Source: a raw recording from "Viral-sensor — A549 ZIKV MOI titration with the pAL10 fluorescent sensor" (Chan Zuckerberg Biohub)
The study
Live A549 human lung adenocarcinoma cells carrying a fluorescent Zika-virus sensor were filmed on a Dragonfly confocal, in one uninfected well and in wells given Zika virus at MOI 0.2, 1 or 5, with 16 fields per condition.

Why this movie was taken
It is one of 16 fields of the MOI 0.2 well, the lowest dose, in a collection made to follow the sensor over time across virus doses. Nobody chose it for what it shows. Left panel: sensor fluorescence (white). Right panel: label-free phase of the same field, one plane. From general knowledge, not the record, such sensors are anchored in the endoplasmic reticulum and move into the nucleus once cut by the viral protease. There are 100 frames, 30 min apart, from 0 to 49.5 h after the first frame; time since infection is not recorded. Scale 0.412 µm per pixel. Fluorescence is a projection that may not span the full cell depth, shown at gamma 0.7 with fixed contrast; the brightest parts can saturate. Bleaching, drift and focus are uncorrected. Fields of one well may overlap.

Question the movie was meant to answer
Do the sensor's brightness and location within cells, and the cells' number and shape, change over time at this virus dose, and if so when and in which cells?

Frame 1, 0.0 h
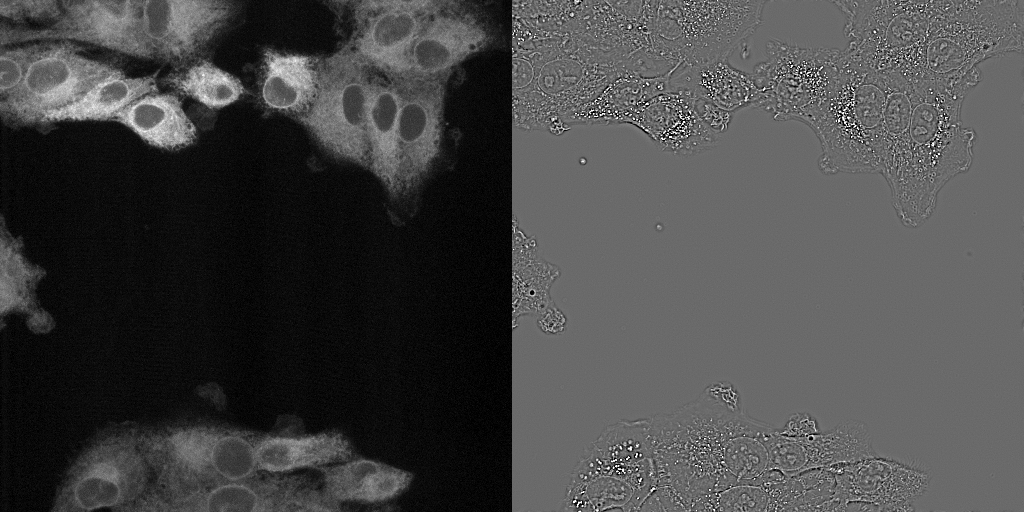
These A549 lung epithelial cells carry a sensor, pAL10, that probably sits in the endoplasmic reticulum (ER) membrane, and in every cell clear enough to judge it still looks uncut. It fills a lacy cytoplasmic network and outlines each nucleus with a thin rim, as expected because the outer nuclear membrane is continuous with the ER, while the nuclear interiors stay darker. The faint signal inside nuclei could be ER above and below them in the projection, or a little free reporter.

In other work, Zika virus translates its genome at the ER as one polyprotein, which the viral NS2B-NS3 protease helps cut on the cytosolic side. A sensor of this kind would be cut by the same enzyme, freeing its fluorescent part to enter the nucleus, so nuclear filling would report protease activity rather than viral entry. At MOI 0.2 most cells should escape the first round of infection, and later spread could recruit them.

The cells form spread, adherent islands around bare substrate, with thin lamellae and a few ruffled protrusions at their free edges. Brightness already differs between neighbours, probably through unequal sensor expression, so location will be a safer readout than intensity. Granules, perhaps lipid droplets or lysosomes, crowd some cells, but they do not identify infection.

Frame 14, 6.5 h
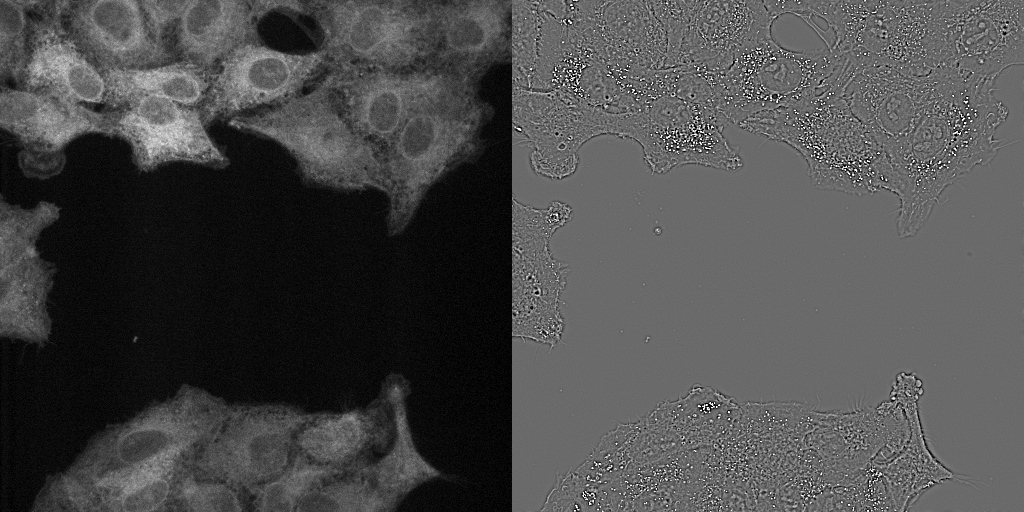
The cells are crawling and rearranging, while the sensor gives no convincing sign of cleavage. In nuclei clear enough to judge, the rim persists and the interior stays darker than the surrounding ER. Nuclei did look paler within the first hour or two, but this happened in many cells together and then levelled off. A shift in focus, or more ER overlapping the nuclei as cells settled, explains that better than protease acting in scattered infected cells. Either infection has not reached these cells or too little protease has accumulated to detect.

The bright cells in the upper island shuffle past one another but stay in contact, and by 3 h one has bridged toward the neighbouring group, partly enclosing a patch of bare substrate. In the lower island, an edge cell becomes angular by 3 h and then holds out a long process tipped with ruffles. Actin-driven protrusion and pulling on adhesions probably drive both changes, as in ordinary A549 motility, so shape alone does not indicate infection here.

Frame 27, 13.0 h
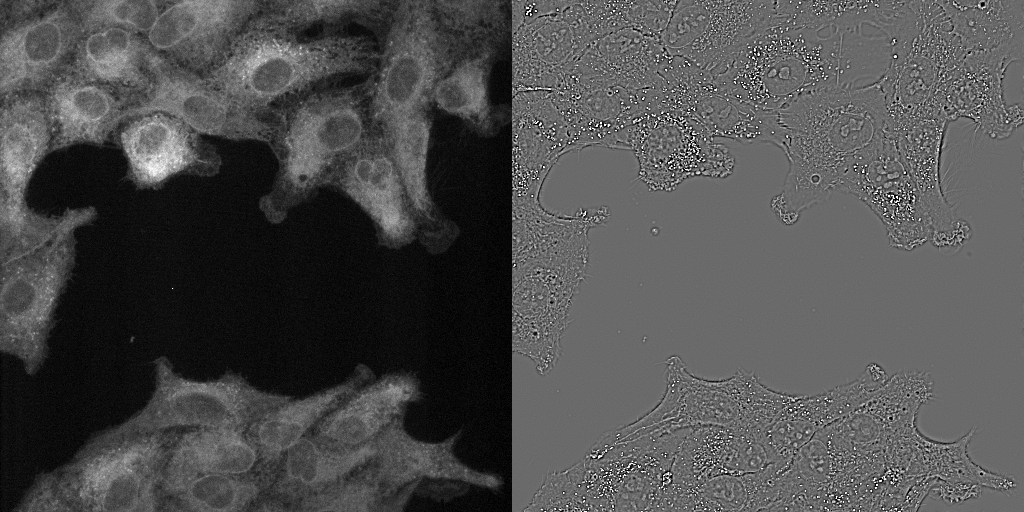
The islands are growing by division and knitting together, with no convincing sign of viral protease activity: nuclear rims persist around darker interiors, including in the brightest cells. At 7 h a spread cell in each island has rounded up around an irregular sensor-free patch, almost certainly condensed chromosomes that keep ER membranes out; both are two small cells by 7.5 h, which then flatten. In the upper island another cell holds elongated sensor-free gaps at 10 h and is two round bodies by 10.5 h, and a cell on its outer flank contracts around a sharp dark patch at 12 h, fringed with retraction fibres, and is two cells by 13 h. Four divisions in six hours show that these cells are cycling freely.

The upper island closes the bare patch it had enclosed by about 11.5 h. By 10 h it also meets the group beside it, leaving a smooth concave edge between them that is probably under actomyosin tension. The bright cell on this edge ruffles, stretches, then contracts into a compact body by 13 h. Its glow rises because its ER is probably piled into a thicker cell, which needs neither new sensor nor cleavage. In the lower island, the long ruffle-tipped process is withdrawn by 10 h as its cell extends another way.

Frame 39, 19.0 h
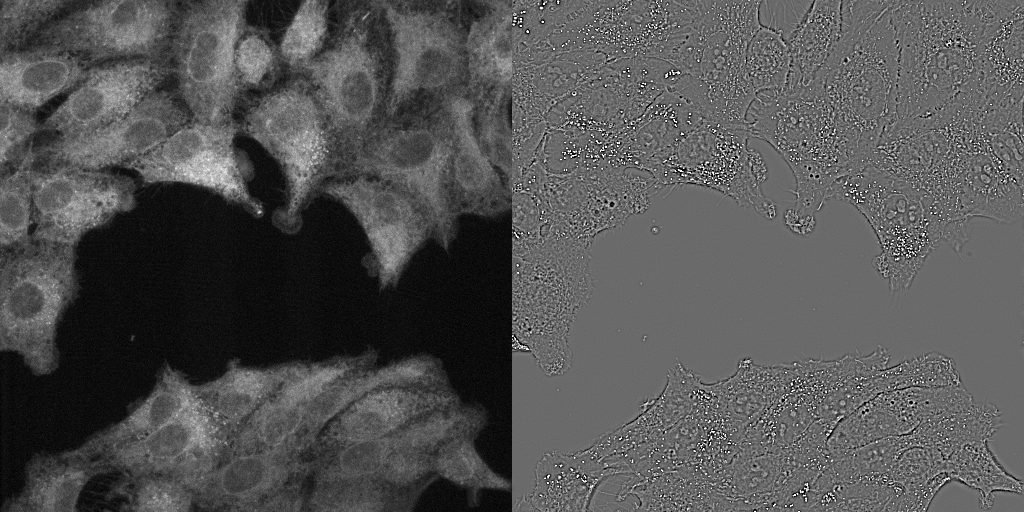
The cells keep dividing and closing gaps, still without convincing sensor cleavage: wherever nuclei are clear, their interiors stay darker than the surrounding ER. In the lower island, a flat edge cell has thickened into a lens around an irregular sensor-free patch by 14 h, almost certainly its chromosomes, and is two cells by 14.5 h. A cell on that island's far flank shows a similar patch at 17.5 h and is two by 18 h. In the upper island, a compact cell with gaps around it at 18 h is replaced by two small bright bodies at 18.5 h, probably new daughters. Their filled look is better explained by thickness and re-forming nuclei than by protease.

The bright edge cell re-spreads from 14 h and dims as it flattens, supporting piled-up ER as the cause of its earlier glow. By 17 h it has reached its neighbour, and the bare patch they enclose is almost shut by 19 h. Round sensor-free holes are visible in that neighbour from 17.5 h. They are probably vacuoles or lipid droplets; Zika can vacuolate other cells [PMC6971992], but with the nucleus still dark they are not evidence of infection here.

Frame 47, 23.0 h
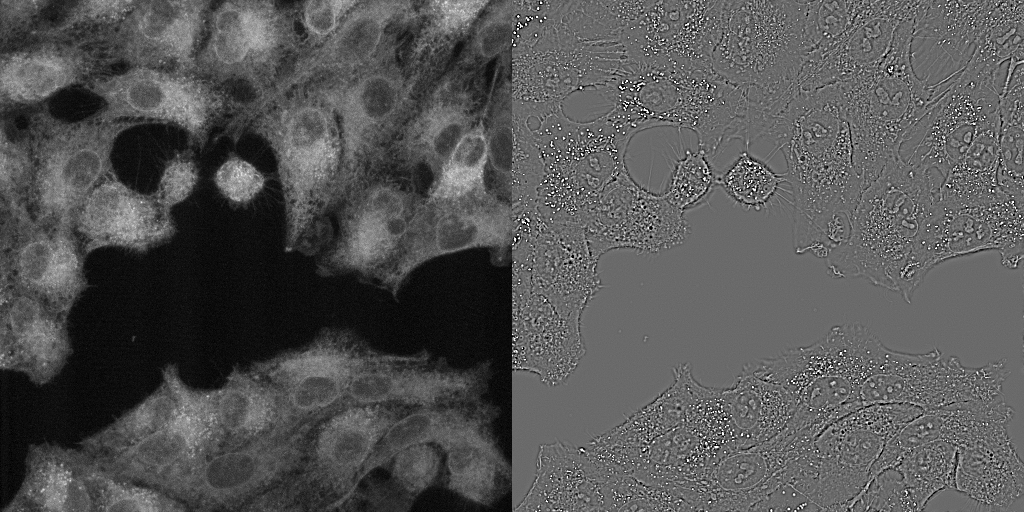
The cells go on dividing, with chromosomes showing as sharp gaps in the ER, and the sensor still looks uncut. At 22.5 h the bright edge cell has pulled in from its neighbours and thickened, with an irregular sensor-free patch in its centre, almost certainly condensed chromosomes that keep ER membranes out. By 23 h it is two rounded daughters held by thin retraction fibres. Its rounding reopened the gaps that its crawling had closed.

An edge cell of the upper island's left flank does the same: it is contracted and fringed with retraction fibres at 19.5 h, two small cells by 20 h, then spreads again with dark nuclei. A third, deeper in that island, shows a dark chromosome-like patch at 19.5 h. A compact bright cell that appears at the edge of the view by 21 h elongates and crawls into the sheet with a rimmed nucleus by 22.5 h; it may be a new daughter too.

The small bright bodies from 18.5–19 h regain rimmed nuclei, so their filled look was not cleavage. Free reporter should probably spread through a mitotic cell; the sharp exclusion suggests the sensor is still membrane-bound.

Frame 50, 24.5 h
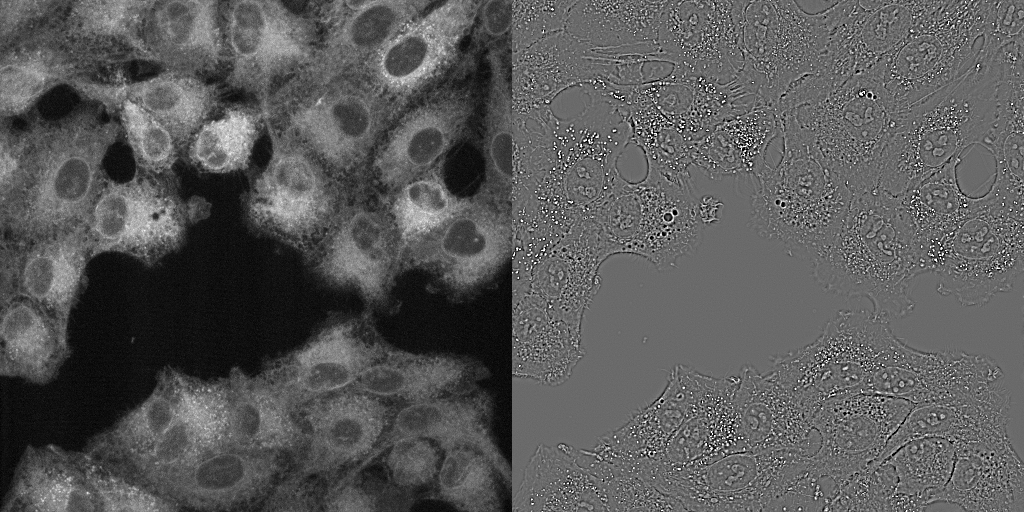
The newly divided daughters are rebuilding their nuclei and rejoining the sheet, and the sensor still shows no sign of cleavage. At 23.5 h they become elongated and meet at pointed ends. By 24 h nuclear rims are returning, and by 24.5 h both nuclei are darker than the dense ER around them. Bright lines crossing the brighter daughter's nucleus are probably envelope folds, before the nucleus has fully expanded. The uncut sensor thus re-forms the envelope with the ER. Nuclei look crisper across the field, more likely from focus than a sensor response.

A bright cell enters from the top edge by 23.5 h; its nucleus is sharply dark, so its brightness reflects expression or thickness, not protease.

Free edges ruffle strongly, and the two islands nearly touch by 24.5 h. The edge cell below the daughters, the same neighbour that held round holes at 18 h, ruffles and by 24.5 h has a cluster of round sensor-free vacuoles again. Ruffles can close into macropinosomes, a likely source, and its nucleus stays rimmed, so vacuoles alone still do not indicate Zika.

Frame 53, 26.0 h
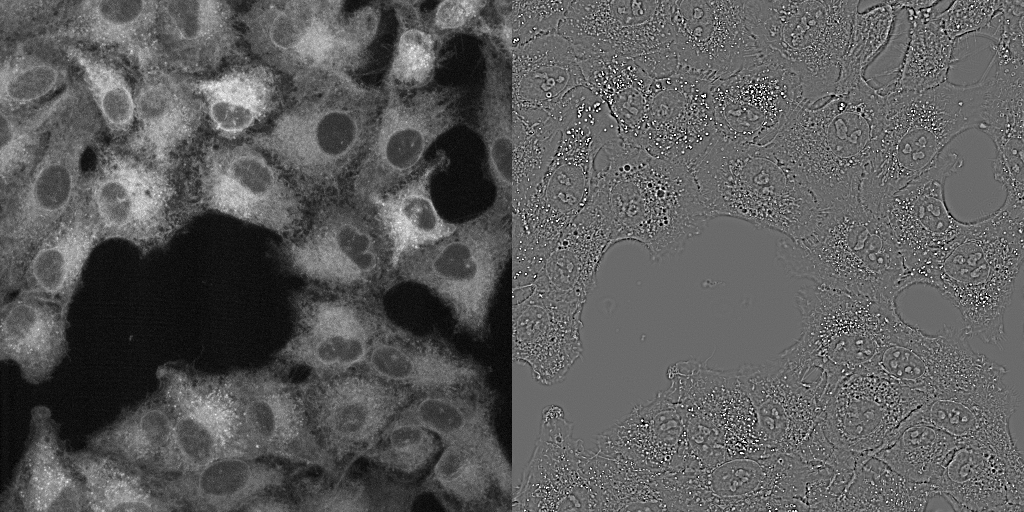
The two islands have now fused, and the cells show no sign that protease has freed the sensor. The vacuolated edge cell's ruffle reaches the cell opposite by 25 h, and their lamellae fill the inlet beneath the bright daughter by 25.5 h. Farther right, cells of both islands join and enclose a bare patch that is rounded by 26 h. The smooth concave margins left behind suggest actomyosin tension along the joined edges.

The bright cell that entered from the top edge is probably dividing. It shrinks from its neighbours at 25 h, becomes spindle-shaped around an irregular sensor-free patch at 25.5 h, probably its chromosomes, and by 26 h two compact bright bodies lie apart beside newly opened gaps.

Nuclei pale at 25 h and look sharply dark again at 26 h in many cells together, which fits focus, not cleavage. The bright daughter's nucleus still has a bright line between two lobes, so its envelope fold has persisted as the cell re-spreads; another cell near the junction also has a lobed nucleus.

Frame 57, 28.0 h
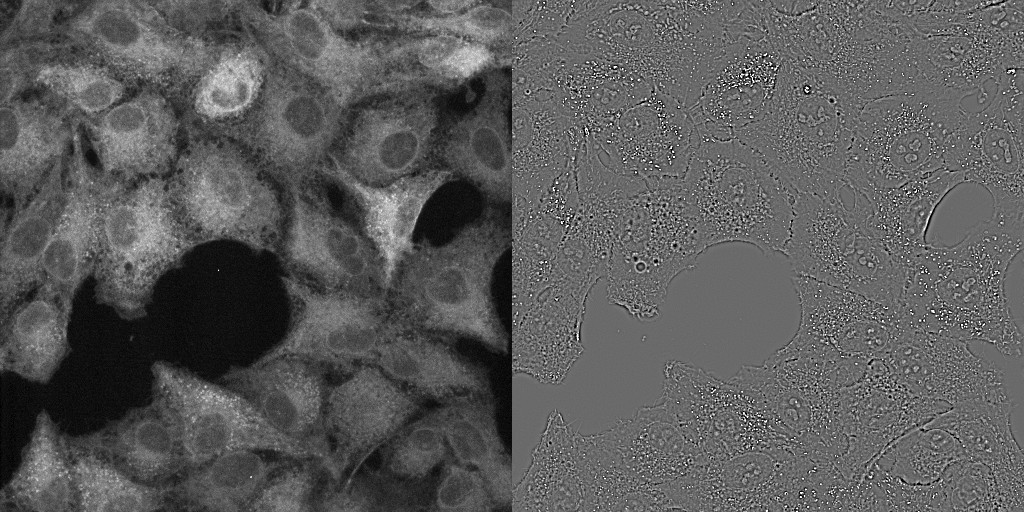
The fused islands keep sealing their gaps, with no convincing sensor cleavage. The bare patch enclosed at their junction shrinks between 26.5 and 27 h and is closed by 27.5 h. Ruffles at its margin at 26.5 h suggest that crawling lamellae contribute, alongside any actomyosin tension in the edge.

Beside the remaining patch farther up, the bright cell is being stretched into a triangle, drawing a tail toward the closing gap and a smooth concave edge along the patch. Its nucleus narrows against that edge from 26.5 h, probably squeezed by tension. At 27.5 h the nucleus is hard to tell from the ER, and at 28 h only a faint narrow outline shows; with the cell this taut and densely filled, overlapping ER is likelier than protease, but it is one to watch.

The bright daughters near the top edge flatten and largely refill the space opened by division. The vacuolated cell ruffles into the large inlet, with larger round vacuoles by 28 h. Other nuclei pale at 26.5 h, darken at 27 h and pale again, again fitting focus.

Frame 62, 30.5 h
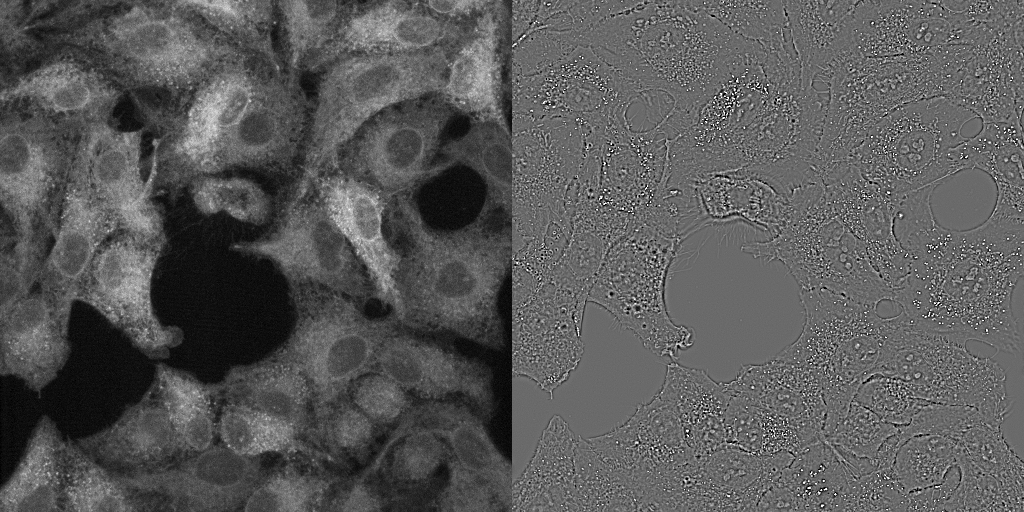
The cells are still cycling, and the sensor stays membrane-bound through it. In the lower island, one cell has contracted around a sharp sensor-free patch by 29 h, probably its chromosomes, and is two cells by 29.5 h. A neighbour does the same about half an hour later. Both pairs are re-spreading by 30.5 h. The cell above the large inlet loses its clear nuclear outline by 29.5 h, draws back its edges by 30 h, and is a compact body beside retraction fibres at 30.5 h. Its irregular dark interior suggests mitosis, but no daughters are visible yet.

The taut bright cell's nucleus is sharply rimmed and dark again from 28.5 h, so its indistinctness at 28 h was not cleavage. By 30 h it has swung away from the bare patch and narrowed, while that patch rounds up.

The vacuolated cell reaches across the inlet, retracts at 30 h leaving fibres, then ruffles out again, almost splitting the inlet.

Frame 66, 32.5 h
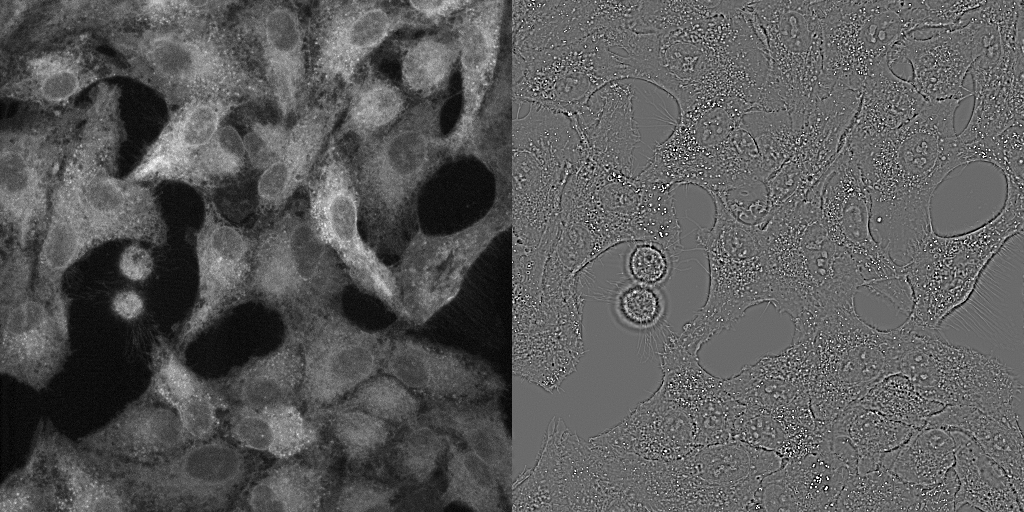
A burst of divisions loosens the sheet, and the sensor still looks uncut throughout. The cell above the large inlet was indeed in mitosis: it is two round daughters at 31 h, which elongate apart by 31.5 h and have rimmed, darker nuclei by 32.5 h. The lower daughter ruffles down to the cells opposite, splitting the inlet. In the upper right, a cell contracted around a sensor-free bar at 31.5 h, probably its chromosomes, is two compact cells by 32 h.

The vacuolated cell rounds up around a darker centre by 32 h amid retraction fibres and becomes two round bodies by 32.5 h. Their similar size favours division over death, so its vacuoles did not prevent cycling. A dim cell divides beside the bright daughter from 23 h, which has itself been drawn into a triangle: the dim cell is rounded with an irregular sensor-free centre at 31.5 h, and two adjacent rimmed nuclei lie there by 32.5 h. A cell at the right edge contracts by 32.5 h, perhaps entering mitosis.

Each rounding opens gaps, and neighbours left under tension probably make the smooth concave margins. Low-dose infection, if present here, is not visibly stopping proliferation.

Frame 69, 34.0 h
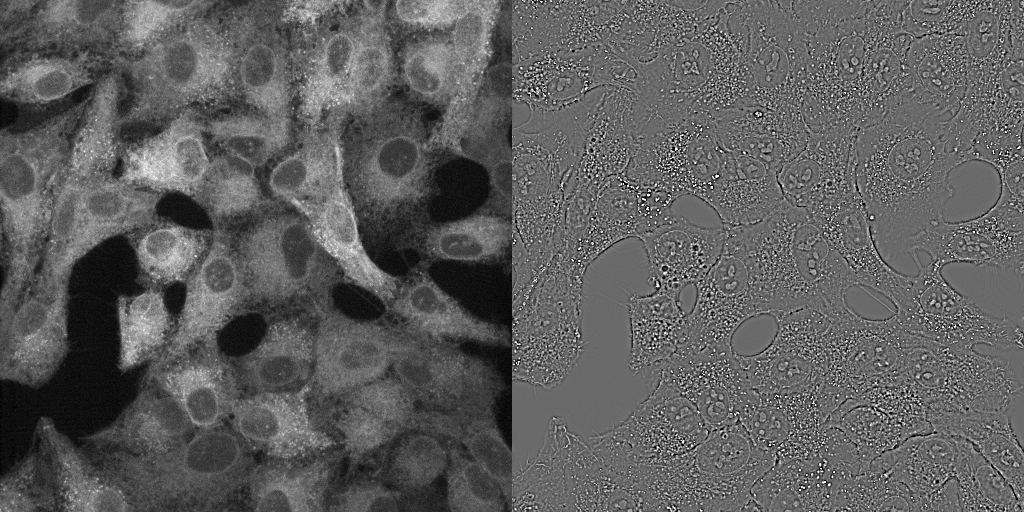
The divided cells are spreading back into the sheet and closing the gaps that mitosis opened, with no convincing sensor cleavage. The two round bodies were indeed daughters: both flatten onto neighbouring cells by 33 h, and the upper one has a rimmed, darker nucleus by 34 h. It contains round vacuoles again, probably inherited or newly formed. Their spreading splits the inlet into smaller gaps, and the patch below it also shrinks.

Near the right edge, the contracted cell becomes two compact bodies at 33 h, which re-spread by 34 h with dark nuclei, so it too divided. The dim pair beside the triangular bright daughter spread with their rimmed nuclei side by side.

On the left, a cell extends upward and the large upper gap has narrowed to remnants by 33.5 h and nearly closed by 34 h, while the triangular cell withdraws its tail. The taut bright cell's nucleus pales at 33.5 h but is rimmed again at 34 h; overlying ER remains likelier than protease.

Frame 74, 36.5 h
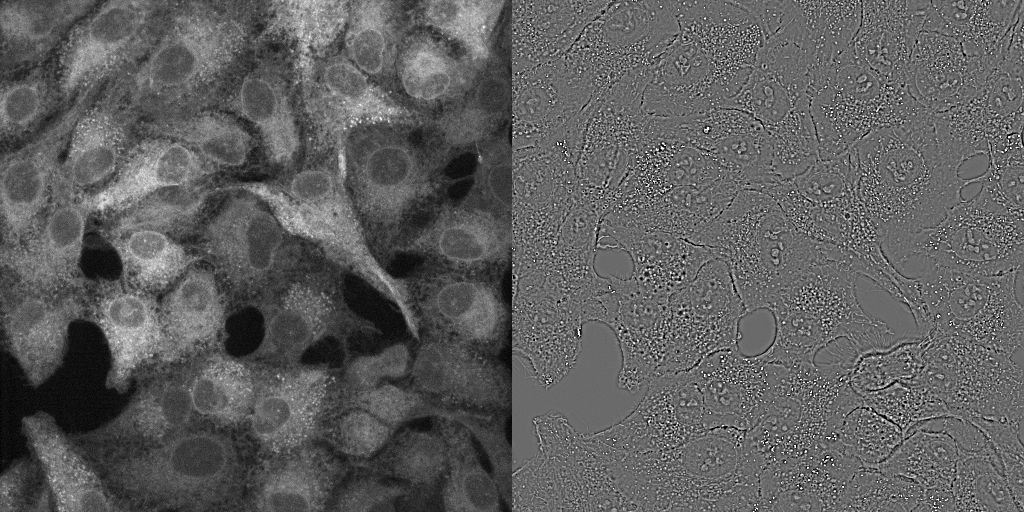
The daughters of the vacuolated cell finish re-spreading and close much of the sheet, with no convincing sensor cleavage. At 34.5 h the lower daughter throws ruffles toward the cells across the inlet. It meets them by 35 h, cutting off a small patch from the open inlet, and the gap between the daughters and their neighbour shrinks away by 36.5 h. Both daughters keep rimmed nuclei; bright lines across the lower one's are probably envelope folds. The gaps near the right edge also shrink or close.

The taut bright cell sends a thin process leftward from 35.5 h and pulls its tail along a widening patch. Its own nucleus is hard to trace from 35 h, probably hidden by dense ER; no bright nucleus appears. In the lower right, a cell contracts around a dark patch by 36 h and gives compact bodies beside a new gap by 36.5 h, probably dividing.

In the upper right, a cell's ER is massed in the hollow of an indented nucleus, covering it at 35.5 h, though the nucleus itself stays rimmed and dark. Zika concentrates ER beside the nucleus in other work [PMC10754076], but uninfected cells in the control well also hold ER against indented nuclei, so thickening or crowding is enough to explain it.

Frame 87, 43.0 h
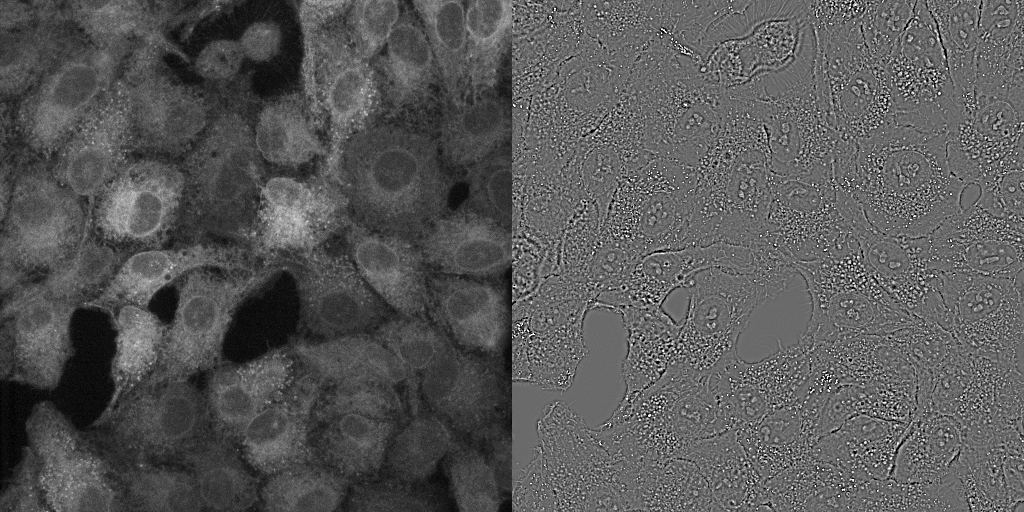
The cells keep dividing in the nearly closed sheet, and several gather their ER to one side of the nucleus without any clear nucleus filling with sensor, as cleavage would predict. At the bottom, a large dim cell shows a sharp cross-shaped sensor-free patch at 39.5 h, almost certainly its chromosomes, and is two cells by 40 h. Near the top, a spread cell shows a similar patch at 42.5 h and is two rounded bodies amid retraction fibres at 43 h.

The bright elongated cell on the left becomes compact by 40 h, and by 41–43 h its ER is massed beside an indented nucleus that is still dark. A dimmer cell to its upper right shows a similar mass at 40 h. In other work Zika gathers ER into compartments beside the nucleus [PMC10754076, PMC13517270], but uninfected control cells mass their ER beside indented nuclei at the same hours, so contraction or crowding is the simpler reading.

The taut bright cell parts from its neighbour, whose nucleus travels down the shared tail from about 38 h, so some of that tail was probably the neighbour's. Relieved of tension, the bright cell bunches up, and its nucleus is rimmed again by 38.5 h; dense ER obscures it at 41 h, but a rim returns by 43 h. Several gaps close, while the arching vacuolated daughter borders a new one that opens by 39 h and then shrinks.

